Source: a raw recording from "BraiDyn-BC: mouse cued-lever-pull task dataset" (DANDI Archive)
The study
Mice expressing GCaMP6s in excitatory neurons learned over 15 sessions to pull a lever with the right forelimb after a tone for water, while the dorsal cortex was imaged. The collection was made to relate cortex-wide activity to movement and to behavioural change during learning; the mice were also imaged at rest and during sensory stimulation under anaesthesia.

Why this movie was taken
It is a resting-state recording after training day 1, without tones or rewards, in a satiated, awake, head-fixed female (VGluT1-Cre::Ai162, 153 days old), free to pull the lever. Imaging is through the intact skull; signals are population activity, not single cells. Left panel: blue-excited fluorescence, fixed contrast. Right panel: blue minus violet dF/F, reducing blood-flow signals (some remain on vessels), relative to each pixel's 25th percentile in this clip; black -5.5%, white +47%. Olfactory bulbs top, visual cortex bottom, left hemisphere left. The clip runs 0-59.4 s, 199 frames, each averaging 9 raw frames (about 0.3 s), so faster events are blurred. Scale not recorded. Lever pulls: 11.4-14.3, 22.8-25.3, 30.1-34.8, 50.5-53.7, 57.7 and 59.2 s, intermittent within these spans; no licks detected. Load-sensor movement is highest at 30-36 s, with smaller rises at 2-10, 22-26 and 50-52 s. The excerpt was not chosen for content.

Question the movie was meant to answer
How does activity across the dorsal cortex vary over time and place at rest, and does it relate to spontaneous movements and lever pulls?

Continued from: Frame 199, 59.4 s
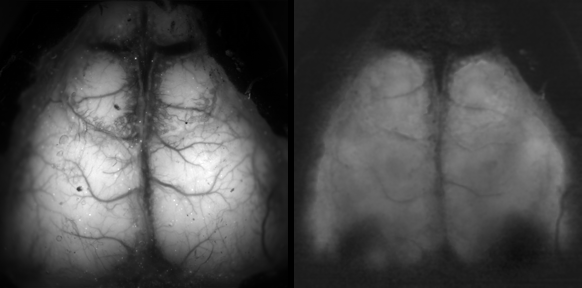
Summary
Excitatory neurons of the dorsal cortex, coupled through callosal, corticocortical and thalamic pathways, alternated between brief surges across both hemispheres and slower regional activity; GCaMP6s reports this as population calcium. Fourteen surges appeared, at 0.9, 3.0, 4.8, 6.9, 11.4, 14.4, 18.0, 20.1, 43.8, 45.6, 47.1, 53.4, 57.6 and 59.4 s, usually rising within one or two frames. They form two groups separated by 24 s that contain the two strongest movement bouts. Most that were followed to their end faded within about a second, often below reference, probably through inhibition and adaptation, with residual blood volume possible. Their weighting varied: central at 4.8 s, posterior at 6.9 and 20.1 s, frontal and lateral at 18.0 s, lateral at 43.8 and 53.4 s, and frontal after a visual lead at 47.1 s. Between surges, activity passed from frontal to lateral cortex (28.5-30.0 s) and, with a surge on the way, to posterolateral cortex (41.4-45.3 s). During body movement, paired central patches, probably limb and trunk somatosensory cortex, stayed active for longer (24.6-26.1, 31.5-34.2, 50.7-51.9 s). Visual cortex peaked after the largest bout (about 38 s).

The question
The movie answers partly. Activity varies on two scales: surges lasting about a second, and regional phases lasting seconds, both largely symmetric. Body movement relates most clearly to the central patches: in 2 s bins their activity above the cortical average follows the load sensor (rank correlation about 0.7), whereas the cortical average itself does not (about 0.1). Lever pulls divide in two. Pulls within movement bouts came with central activity and no surge; the five pulls outside bouts (11.4, 14.3, 53.3, 57.7, 59.2 s) each fell within about one frame of a surge. Nine surges had no pull, so a surge does not require one. Frontal activity preceded some pulls but not the one at 50.5 s, also preceded pull-free surges, and had no consistent left bias. One minute, few pulls, 0.3 s averaging and no face or pupil record leave cause and order unresolved.

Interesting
1. Surges were absent during sustained movement yet met every isolated pull. A surge may provoke a small movement, or arousal may trigger both. Their size, bilateral spread and rate (about 0.24 per second) resemble interictal-like events in some GCaMP6 lines (0.1-0.5 per second, PMC5604087), though that study saw none in seven Slc17a7-Cre;Ai95 mice and these surges vary in pattern. At rest, one untrained mouse of the present line showed similar flashes and another none. Confidence: high in the surges, low to moderate in the pull link, low in mechanism. Test with electrical recording, faster imaging, pupil and limb video, and a control line.

2. Posterior visual areas were sharply spared at 18.0, 53.4 and 59.4 s, yet lit up almost alone at 46.8 s, before the surge at 47.1 s. They may sometimes recruit frontal cortex, or a shared input may reach them first; local inhibition or distinct thalamic drive could spare them. Confidence: high in the order at 46.8 s, low in the mechanism. Test with interneuron and thalamic recordings, visual-cortex silencing, and varied light and sound.

3. The olfactory bulbs tracked the load sensor (rank correlation about 0.7), stayed low in most later surges, and brightened after only some (20.7-21.0, 48.0 s). Sniffing during movement or cortical feedback could explain this. Confidence: low, given residual motion and blood signal. Test with respiration recording and piriform or feedback silencing.

